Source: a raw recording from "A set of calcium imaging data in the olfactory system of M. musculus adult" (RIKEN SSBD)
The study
In vivo two-photon GCaMP imaging of sensory neurons, their axon terminals in glomeruli, and mitral/tufted cells. The collection was made to compare activity during nasal airflow (natural breathing, artificial sniffing or continuous flow) and during odors at several dilutions.

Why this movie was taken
It is one trial of an odor series, not selected for its content, and may be uneventful. A living, tracheotomized adult mouse expresses GCaMP3 (brighter when calcium rises), inferred to be in mitral/tufted cell dendrites in glomeruli. Odor: limonene, 1:100 (from the file name). Artificial sniffing, one cycle per 0.6 s, is inferred. Stimulus times are not recorded; odor onset near 55 s is inferred from other trials of the series and is uncertain; offset is unknown. Both panels show the same 509 x 509 µm field (1.99 µm per pixel). Left: gray fluorescence. Right: dF/F against the mean of 48-53 s; black no change, red +30%, yellow +80%, white +150% or more, blue -25%, cyan -50%. 88 frames, 0.429 s apart, cover 39.9-77.3 s of an 81 s recording. A 3-frame running mean and 4 µm blur soften changes; motion, bleaching and detector offset are uncorrected. Single sniffs cannot be resolved; fast flicker or banding may be aliasing.

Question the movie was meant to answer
Does fluorescence in this field change around the presumed odor period, and if so where, when and in which direction?

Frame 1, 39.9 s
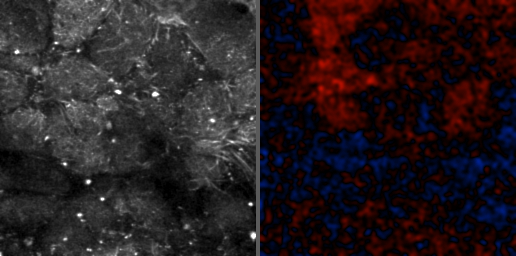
This is the glomerular layer of a living mouse's olfactory bulb, where odor signals first pass from nose to brain. The rounded domains, roughly 100 µm across, are glomeruli: known from other work to gather axons of sensory neurons expressing one receptor type, which release glutamate onto mitral and tufted cell dendrites. GCaMP3, probably in those dendrites, gives the domains their fine, fibrous texture, and thicker processes run between some of them. Dark gaps probably hold unlabelled periglomerular cells, glia and vessels; the compact bright spots could be small labelled profiles or autofluorescent deposits. Local inhibitory neurons can also push mitral/tufted activity down, so limonene could raise calcium in some glomeruli and lower it in others. Artificial sniffing should deliver air rhythmically, and airflow alone can drive some sensory neurons.

About 15 s before the presumed odor onset, the network is not uniform. A cluster of neighbouring glomeruli and one separate domain sit modestly above their 48-53 s level, by about 7-11% on average, while a band of tissue beside the cluster sits slightly below, by about 4%. The glomerulus-like outline of the raised patches favours ongoing, possibly airflow-driven, dendritic activity, but bleaching, slow drift or aliased sniff rhythm could contribute. One frame cannot separate these.

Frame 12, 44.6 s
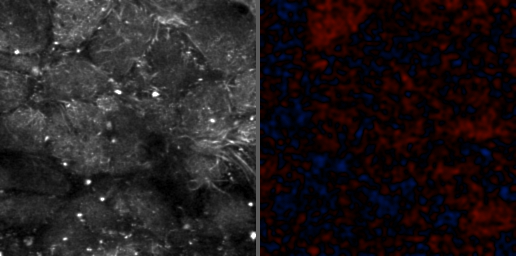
The glomeruli keep fluctuating at rest, with no lasting change about 10 s before the presumed odor. The cluster raised at 39.9 s largely returns to its 48-53 s level by about 42.5 s, leaving mainly the glomerulus at its upper end modestly raised, by about 7%, at 44.6 s. The separate domain brightens, fades, rises again near 43.8 s and has dimmed by 44.6 s. Such reversals argue against bleaching or slow drift as the main cause, and the repeated involvement of the same glomeruli suggests their mitral/tufted dendrites receive rhythmic, probably airflow-driven input.

Part of the band beside the cluster, slightly low at 39.9 s, is about 9% above baseline by 40.8 s, so it is not steadily suppressed. Because the image is probably scanned line by line, different parts of one glomerulus may be caught at different sniff phases, and the slow waxing and waning may be aliased. The fine dendritic structure stays in place, so a large focus shift is unlikely.

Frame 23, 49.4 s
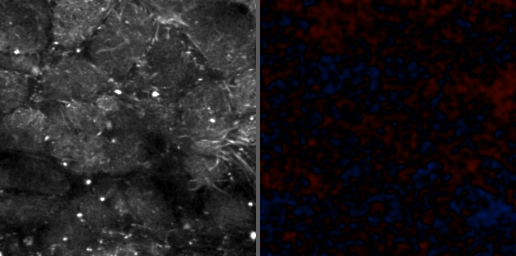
About 6 s before the presumed odor, mitral/tufted dendrites in a few glomeruli still show small, reversible calcium changes, with no sustained response. The upper glomerulus is raised at 44.6, near 46 and near 48 s and weaker between, repeating roughly every 1.5 s. A 0.6 s sniff sampled every 0.429 s would alias to that period. The lower part of the large central glomerulus carries the same 1.5 s rhythm over the first 10 s, so these swings probably reflect airflow-locked input rather than a truly slow rhythm. The running mean strongly damps this rhythm, so the underlying swings must be larger than they look.

The large central glomerulus, part of the cluster raised at 39.9-40.8 s, is active again: its upper part rises near 45.1 s and stays about 5% above baseline to 46.8 s, the lower part rises intermittently, and both are near baseline at 49.4 s. The partial filling fits scanning across sniff phases better than calcium spreading through the dendrites. The separate lower domain falls to baseline by about 46 s, is briefly raised again near 48.1 s, and returns to baseline. The quieter map at 49.4 s is partly expected, because this frame lies within the reference window.

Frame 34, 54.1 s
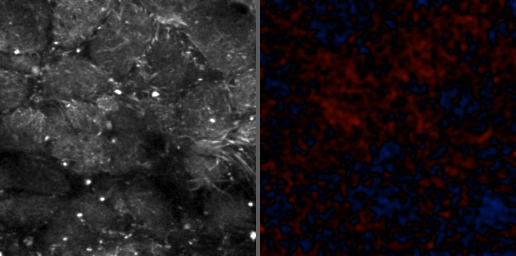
Mitral/tufted dendrites keep fluctuating weakly around rest, and no limonene response can be identified by 54.1 s, just before the presumed onset. From 50.2 to 52.4 s, shallow rises and dips move among glomeruli: the large central one dips near 51.9 s while tissue above it is slightly raised. Much of this interval sits in the reference window, so small departures both ways are expected.

At 53.2 s the upper-right domain rises, and by 54.1 s several adjoining glomeruli through the upper middle of the field are modestly raised. The topmost glomerulus, raised at 49.4 s, and the separate lower domain are instead slightly below baseline. This mixture makes a uniform brightness shift unlikely, and suggests input arriving, or being scanned, at different sniff phases; dips need not mean inhibition. The 54.1 s rise is broader than its neighbours but no stronger than the swings at 39.9 s. Only persistence would favour early odor drive over resting, airflow-linked activity.

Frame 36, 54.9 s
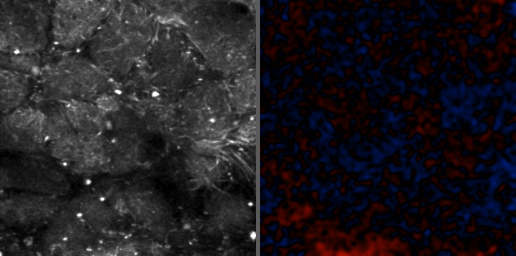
Mitral/tufted dendrites in glomeruli along the lower edge of the field begin a new calcium rise at 54.9 s, while the broad rise through the upper middle fades. That earlier rise is weaker by 54.5 s and nearly gone at 54.9 s, so it did not persist and fits resting, probably airflow-linked activity rather than early limonene drive.

The new rise averages roughly 10% above baseline along the lowest edge, reaching about 20% in places, with a weaker patch to its left. Both were near rest at 54.5 s, and neither stood out in the earlier swings. The timing matches the presumed odor onset, so receptor neurons may be starting to excite these dendrites. Being lowest need not mean responding first: if scanning runs downward, a sudden onset late in a frame would appear there before elsewhere. Two repeat trials also begin in the lower field, but the boundary of the first rise lies at a different height in one of them, as expected if the onset catches the scan at different moments. The running mean also blends in the next frame, diluting and slightly advancing the onset. Shallow dips elsewhere remain within resting fluctuation, so inhibition is not shown.

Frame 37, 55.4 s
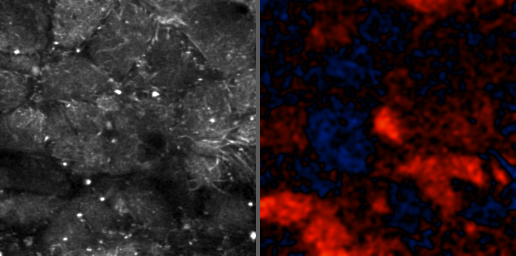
Limonene is now probably driving several separate glomeruli: calcium in their mitral/tufted dendrites climbs together within one frame, beyond the resting swings. The lower-left domains strengthen to roughly 20-25% above baseline, and new rises appear in a compact domain beside the large central glomerulus (about 28%), in tissue near the thick processes at lower right, and at the top edge. A glomerulus at the left margin, on the far side of the central one, also starts to rise, by about 6%. Such a patchwork fits receptor-specific input, since neighbouring glomeruli receive axons carrying different receptors. The compact domain is dim at rest, so its high dF/F need not mean the largest calcium entry.

The near-simultaneous rise at top, middle and bottom supports the idea that the lower edge led at 54.9 s because of scan order, though it does not prove it.

The large central glomerulus falls slightly below baseline, by about 4-5%, across most of its outline. Local inhibitory neurons could be suppressing its dendrites, or they could be losing excitation, but it dipped similarly before the odor, so persistence is needed to tell.

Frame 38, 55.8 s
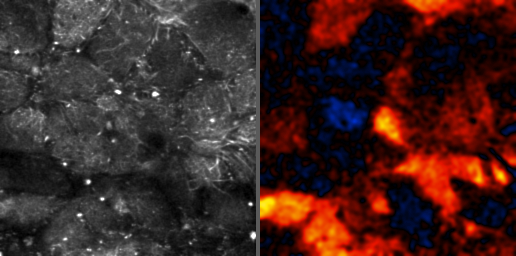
Mitral/tufted dendrites in the limonene-sensitive glomeruli load with more calcium, now well beyond any resting swing. The compact domain and the left-edge domain roughly double their rise, to an average near 53% above baseline with brighter cores near 65%, and the lower-right tissue and top edge reach about 35-40%. The thick processes at lower right also brighten in raw fluorescence, so this is not just a dim baseline inflating dF/F. The active domains mostly keep their outlines as they intensify, which fits continued receptor input to each glomerulus, probably over successive sniffs, rather than calcium spreading between neighbours. GCaMP3's slow rise and the running mean also stretch the climb.

A glomerulus near the upper left joins more clearly, at roughly 17%, perhaps through weaker or later input.

The large central glomerulus does not stay uniformly low: its lower part returns near baseline while the dip persists above. A domain between active lower areas also remains slightly low. Local inhibition is possible, but both dips are shallow.

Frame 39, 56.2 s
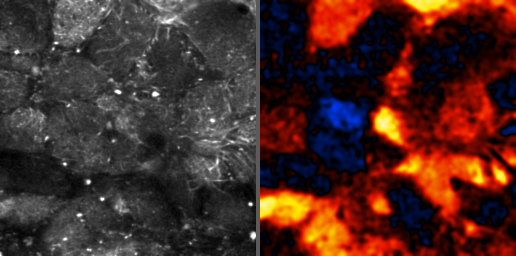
Limonene drive keeps recruiting mitral/tufted dendrites, and the glomeruli climb at different rates. The compact domain rises furthest, to about 87% above baseline on average and over 100% at its core, and also brightens in raw fluorescence. The upper-left glomerulus doubles to about 34%, filling its outline evenly, while a narrow domain above the compact one and the rounded glomerulus at right, one of those that fluctuated before the odor, reach about 28% and 21%. The lower-right tissue still rises, but more slowly, from about 34% to 44%. The left-margin glomerulus beyond the central one reaches about 12%. Different receptor affinities or differing local inhibition could produce this spread.

The large central glomerulus now falls further, to about 13-20% below baseline in its upper part, and its lower part dips again. Its dip has lasted three frames and deepened as neighbours rose, with a sharp border against the compact domain. That strengthens the case for real suppression, but not for one cause: periglomerular or other local interneurons could act on its dendrites, or its excitatory, airflow-driven input could fall. In other mice, suppressed mitral/tufted calcium was nearly always matched by a fall in glutamate input (PMC8059884), which favours the second.

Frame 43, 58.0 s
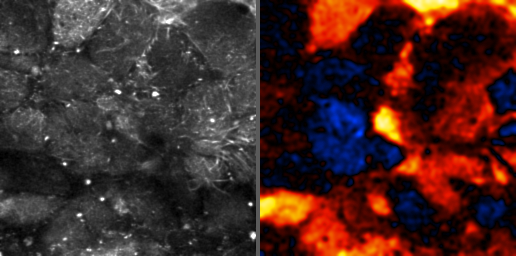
Limonene-driven glomeruli now diverge in time course while suppression becomes more widespread. Mitral/tufted dendrites in the lower-right tissue lose calcium steadily, from about 44% above baseline to 28%, and the lower-left domain falls from about 52% to 31%, so 56.2 s was near their peak. The left-margin glomerulus beyond the central one has already returned to baseline, making its response the briefest. The compact and narrow domains and the rounded right glomerulus peak near 57.1 s and then fade, while the upper-left glomerulus and top edge peak near 56.7-57.1 s and ease only slightly, to about 40% and 102%. The lowest edge instead keeps rising. Receptor adaptation, presynaptic inhibition of sensory terminals or growing local inhibition could produce the early declines; one shared decline in odor delivery fits less well.

The central glomerulus now stays below baseline across most of its outline for over 2 s, longer than the apparent resting cycle. A wedge below the compact domain, slightly raised at 56.2 s, turns to about 5% below. This favours sustained suppression, through local interneurons or reduced resting input.

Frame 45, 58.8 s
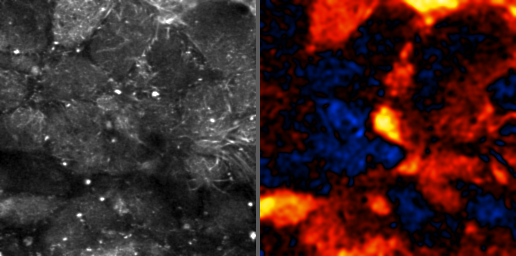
Limonene-evoked calcium is now easing in nearly all excited mitral/tufted dendrites, at different rates. The lower-left domain and the upper-left glomerulus lose most, falling from about 31% to 22% and from 40% to 31% above baseline; the rounded right glomerulus, the narrow domain and the lower-right tissue keep fading; the compact, left-edge and top-edge domains lose only about a tenth of their rise and stay high. So much remaining signal argues against odor simply ending, and the unequal rates fit adaptation or presynaptic inhibition that differs between glomeruli, although aliased sniffing could exaggerate one-frame drops like the upper-left one.

The central glomerulus remains below baseline, but its dip becomes shallower and patchier at 58.8 s, while the adjoining wedge stays low. Its suppression may be easing, or some airflow-driven input returning; one step could also be aliased sniffing. Narrow dips running beside the thick processes at right probably reflect slight tissue displacement rather than suppressed dendrites.

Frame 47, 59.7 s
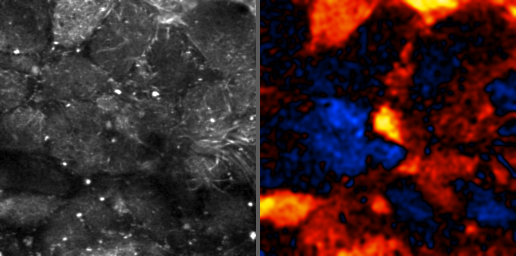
The central glomerulus stays suppressed while limonene drive wanes at different rates in its neighbours. Its mitral/tufted dendrites dip again at 59.2 s and more evenly at 59.7 s, to roughly 11-15% below baseline, and the adjoining wedge stays about 10% low. The shallower dip at 58.8 s was therefore a brief fluctuation rather than suppression easing, possibly aliased sniff rhythm. About 4 s below baseline is too long for a resting swing, but inhibition through local interneurons and lost airflow-driven input both remain possible. The glomerulus above it stays only about 3% low, no larger than its resting fluctuation, so the suppression is not uniform.

The upper-left glomerulus regains about 38%, so its slip at 58.8 s was not the start of steady adaptation. The left-edge domain nearly holds and the compact and top-edge domains decline slowly, whereas the narrow domain above the compact one, the rounded right glomerulus and the lower-right tissue weaken further. Odor is probably still arriving, with adaptation or presynaptic inhibition differing between glomeruli.

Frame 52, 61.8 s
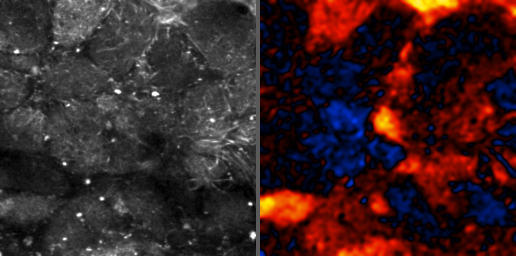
Limonene drive persists, but the compact domain keeps losing calcium while the neighbouring suppression becomes shallower. Mitral/tufted dendrites in the compact domain, declining since their peak near 57.1 s, pause near 70% above baseline until about 60.1 s, then ease to roughly 52% by 61.8 s; the upper-left glomerulus slips from about 38% to 26%. The left-edge and top-edge domains stay strong, and the narrow domain stops fading and slightly regains signal. Odor is therefore probably still arriving, with receptor adaptation or presynaptic inhibition continuing in some of the strongest inputs. In other mice, weaker glomerular responses after prolonged odor were traced mainly to adaptation of the sensory neurons themselves (PMC4585128).

The central glomerulus remains below baseline for more than 5 s, but its dip becomes shallower and patchier over several frames, unlike the one-frame lapse at 58.8 s. Local interneurons may be losing excitation as active neighbours weaken, although their link is not shown, and returning airflow-driven input could look the same.

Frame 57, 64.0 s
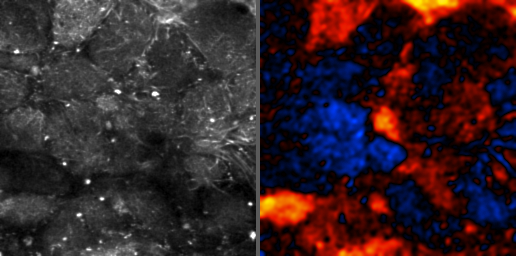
The central glomerulus and the adjoining wedge sink back into suppression while limonene drive keeps waning in some neighbours. Their mitral/tufted dendrites dim more evenly from 62.7 s, reaching roughly 12-15% below baseline by 64.0 s, so the shallower dip at 61.8 s was not lasting relief from suppression. The compact domain wavers, partly recovering at 63.1 s before easing to about 41% above baseline, and the upper part of the lower-right tissue fades from about 19% to 8%. Suppression therefore deepens as these neighbours weaken, which argues against inhibition that simply tracks their activity. Interneurons driven by other glomeruli, or sustained loss of airflow-driven input, remain possible.

The left-edge, top-edge and upper-left domains stay active, so odor is probably still reaching the nose. A dark glomerulus beside the narrow domain turns slightly negative; bleaching or slow drift could contribute to such a shallow dip, but explains the central glomerulus's sharply bounded suppression less well.

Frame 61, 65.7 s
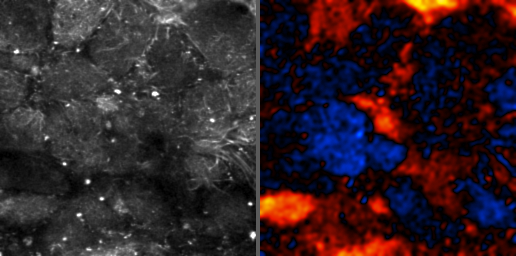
A small domain beside the compact domain is newly recruited about 9 s after the first rise, while other limonene responses keep waning. Its dendrites are only slightly raised at 64.0 s and climb over about 1 s to roughly 26% above baseline on average, near 40% at the core, with a brief plateau at 65.3-65.7 s; the same small oval brightens in place in raw fluorescence, so a simple tissue shift is unlikely. The delay could reflect release from inhibition, slowly accumulating odor, or a response to odor ending. Calcium spreading from the compact domain fits less well, since that neighbour meanwhile eases to about 30%.

The upper-left glomerulus drops to about 16%, and the rounded right glomerulus falls close to baseline, mostly after 64.8 s. Left-edge and top-edge dendrites stay strongly active, so some drive persists, though weakening odor is now harder to exclude. The central glomerulus and wedge remain suppressed with sharp borders, so inhibition, or loss of airflow-driven input, has not lifted there.

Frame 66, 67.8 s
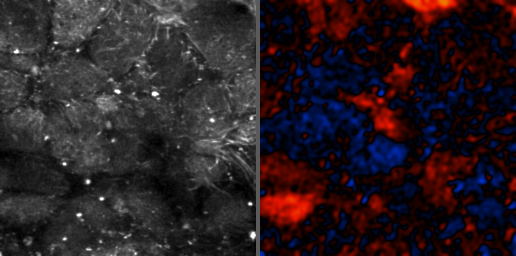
Limonene drive probably begins to shut off near 67.4 s: mitral/tufted dendrites that had stayed strongly active lose calcium together. Until 67.0 s the left-edge, lower-edge, top-edge and compact domains nearly hold. By 67.8 s the left-edge domain falls from about 43% to 26% above baseline, the compact domain from about 36% to 19%, and the lower edge to near rest, while the top edge lags. The fall again shows first at the lower edge, as the rise did, which fits scan order. This shared timing fits odor ending better than the staggered adaptation seen earlier, though offset is unrecorded; two repeat trials fall at the same time. GCaMP3's slow decay and the running mean blur the exact time.

The central glomerulus moves the opposite way, its dip shrinking to a few percent, most in its lower part. Release from odor-driven inhibition or returning airflow-driven input could explain this; the wedge remains suppressed. A resting-dim domain between the central and left-edge ones rises about 8%, perhaps by disinhibition. The small late-recruited domain eased from about 26% to 19% by 66.6 s but then holds through the shutdown, unlike its neighbours, so an odor-off response there is not excluded.

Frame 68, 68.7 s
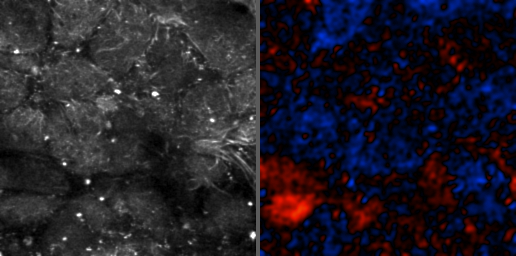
Limonene drive has probably ended for most of this field, and mitral/tufted dendrites clear much of their calcium quickly. The top-edge domain falls from about 36% above baseline at 67.8 s to near rest at 68.3 s, then to about 10% below. The compact and narrow domains also fade to about baseline, and the upper-left glomerulus crosses to about 8% below. These undershoots could reflect adapted receptors passing on less airflow-driven input, lingering inhibition, or reduced excitability after strong drive; bleaching fits poorly, since the glomerulus beside the upper-left one stays flat.

The shutdown is not uniform. The left-edge domain keeps about 22%, its upper neighbour stays raised near 8%, and the small late-recruited domain declines later than the compact one, halving to about 9%. GCaMP3 decay alone explains the left-edge signal poorly, since other glomeruli clear faster; lingering odor at sensitive receptors or continued dendritic firing is possible.

The wedge's dip becomes shallower and less sharply bounded by 68.7 s, so its suppression may be lifting. The central glomerulus hovers only about 3-5% below baseline, including its lower part, so most of its odor-period dip has gone, though recovery is incomplete.

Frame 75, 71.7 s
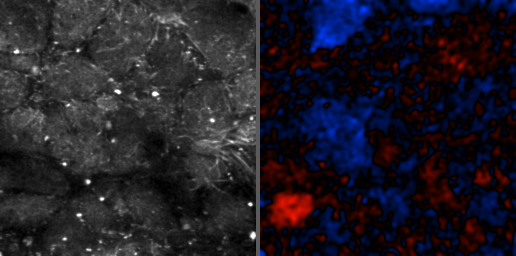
Most limonene-driven dendrites have now cleared their calcium, but after-effects persist and differ between glomeruli. The small late-recruited domain reaches near baseline by about 70 s. The left-edge domain still holds roughly 18-25% above baseline, with sharp borders, while its upper neighbour fades to about 4%. A 3 s near-plateau is hard to explain by GCaMP3 decay, so lingering odor at sensitive receptors or continued dendritic firing is more likely.

The upper-left glomerulus sinks further, to about 13% below baseline across its outline, and the top edge undershoots more, to about 18% below near 69.6 s before easing. Adapted receptors may pass on less airflow-driven input, or inhibition may outlast the odor; general bleaching fits these sharp borders poorly.

Suppression now separates two neighbours: the wedge region climbs above baseline, peaking near 10% at 70.4 s before weakening, perhaps a rebound, while the central glomerulus becomes more evenly low again, at about 8-9% below. After its partial recovery at odor end, its suppression therefore returns and outlasts most of the excitation.

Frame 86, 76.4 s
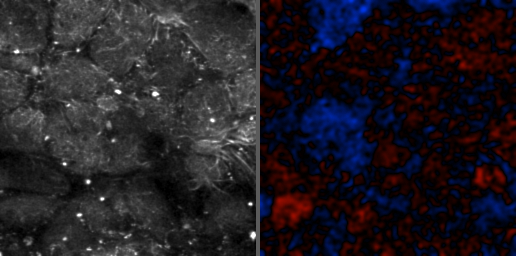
Limonene's after-effects fade only slowly. In the left-edge domain, mitral/tufted dendrites decline from about 18% to 9% above baseline by 76.4 s, dipping near 73.4-73.9 s and partly rebounding near 74.3 s. That uneven tail, about 9 s after the presumed shutdown, is too slow for GCaMP3 decay alone. The wobble keeps the 1.5 s aliased sniff period, and at about twice its pre-odor size, so each sniff probably still drives these dendrites through residual odor at sensitive receptors, rather than firing simply persisting.

The central and upper-left glomeruli remain below baseline within sharp borders. The upper-left glomerulus's sniff-period fluctuation is about half its pre-odor size, which favours weakened airflow-driven input there. Its dip becomes slightly shallower, perhaps an early recovery, whereas the central one is patchier at 72.6 s but then fills in again. The central dip has recurred over about 20 s, interrupted by a partial recovery at odor end, and outlives nearly all the excitation, so ongoing feedback from active neighbours is an unlikely sole cause. Long-lasting inhibition or lost input fits better, though slow local drift could contribute.

The wedge's weak rise returns near 74.7-75.6 s. It stays on average about 5% above baseline after the odor, as it does in two repeat trials, so this is probably a real rebound that waxes and wanes.

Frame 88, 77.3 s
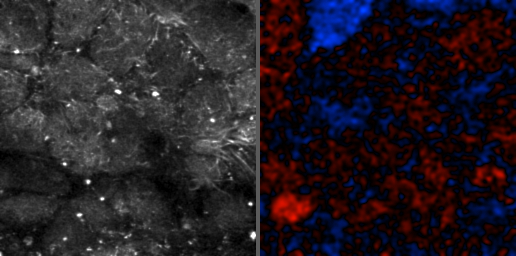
The field has not returned to its resting state by 77.3 s, the last frame shown, and its after-effects pull apart. In the central glomerulus, mitral/tufted calcium climbs back over two steps: the dip shrinks to a patchy remnant of about 7% in the upper part, while the lower part rises slightly above baseline. This could mean easing inhibition or returning airflow-driven input, but similar partial lapses reversed before, so lasting recovery is unproven.

The upper-left glomerulus instead sinks back to roughly 14% below baseline across its sharp outline, so the early recovery suggested at 76.4 s did not hold. Because it was strongly excited earlier, adapted receptors or inhibition outlasting the odor remain likely. Its neighbour at the upper-left corner rises about 6%, which argues against a field-wide brightness loss.

The left-edge domain regains about 17%, so its tail is still fluctuating rather than simply decaying, consistent with residual odor modulated by aliased sniffing.

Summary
In each glomerulus, axons of sensory neurons sharing one receptor type excite mitral/tufted dendrites, while local interneurons can restrain them. GCaMP3, probably in those dendrites, reported calcium. From 39.9 to 54.5 s, glomeruli fluctuated weakly and reversibly; several carried a 1.5 s rhythm, the period expected when 0.6 s sniffs are aliased by slow sampling, so airflow-driven input is likely. From 54.9 to 56.2 s, several separate domains rose together, fitting receptor-specific limonene drive; the compact domain's core exceeded 100% above baseline. Time courses then diverged: a left-margin glomerulus responded for only about 2 s, lower-right and lower-left dendrites declined after about 56.2 s, the compact domain after 57.1 s, while left-edge and top-edge domains stayed strong, suggesting adaptation or presynaptic inhibition that differs between glomeruli. The central glomerulus fell below baseline from 55.4 s, later with an adjoining wedge. A small domain joined at 64.0-65.7 s. Between 67.4 and 68.7 s most remaining excitation collapsed, probably because odor ended, and the central dip partly recovered. After-effects persisted: the left-edge domain stayed raised, the upper-left glomerulus and top edge switched from excitation to a dip, the wedge rebounded slightly, and the central dip returned, becoming patchy at 77.3 s.

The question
Yes: fluorescence changes around the presumed odor period, in both directions. Increases begin at 54.9 s, are widespread by 55.4 s, and remain strong in the compact, left-edge, top-edge and upper-left domains at 58.8 s; most fade by 68.7 s. Decreases occupy the central glomerulus from 55.4 s and the wedge by 58.0 s. At 67.8 s the wedge is still low while excitation is waning; at 77.3 s the upper-left dip and left-edge rise remain. Two repeat limonene trials of the same field show the same main rises, dips, shutdown time and after-effects, so the pattern is tied to the stimulus rather than to chance or drift. The movie answers where, when and in which direction clearly, but cause only partly: stimulus times are unrecorded, none of the three trials is a blank, and drift, though under 1 µm, is uncorrected. Suppression by interneurons and lost airflow-driven input look alike.

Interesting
1. The upper-left glomerulus goes from about 46% above baseline (56.7 s) to about 14% below (77.3 s), and both repeats show the same reversal. Its sniff-period fluctuation is about half its pre-odor size afterwards, which favours adapted receptors passing on less airflow-driven input, though lasting inhibition is possible. Imaging sensory terminals and dendrites together, with airflow stopped in some trials, would separate them.

2. The central glomerulus lies about 10% below baseline during odor, recovers to about 4% below as odor ends, then sinks again. The sequence repeats in three trials, so I am fairly sure of the dip but unsure of the mechanism. In other mice, suppressed mitral/tufted calcium was nearly always accompanied by reduced glutamate input (PMC8059884), so lost excitation deserves as much weight as interneurons acting on the dendrites. Glutamate imaging here, with blank-air trials and local GABA-receptor block, would test it.

3. A small domain is recruited about 9 s late, and the left-edge domain stays raised about 9 s after the presumed shutdown. The left-edge tail keeps an enlarged sniff-period rhythm in all three trials, favouring residual odor delivered sniff by sniff over persistent firing. The late domain is less consistent: in the repeats it rises more weakly and is still raised just after odor ends, so slow odor build-up, disinhibition or an odor-off response remain open. Measured odor concentration, varied pulse lengths and faster imaging would help.

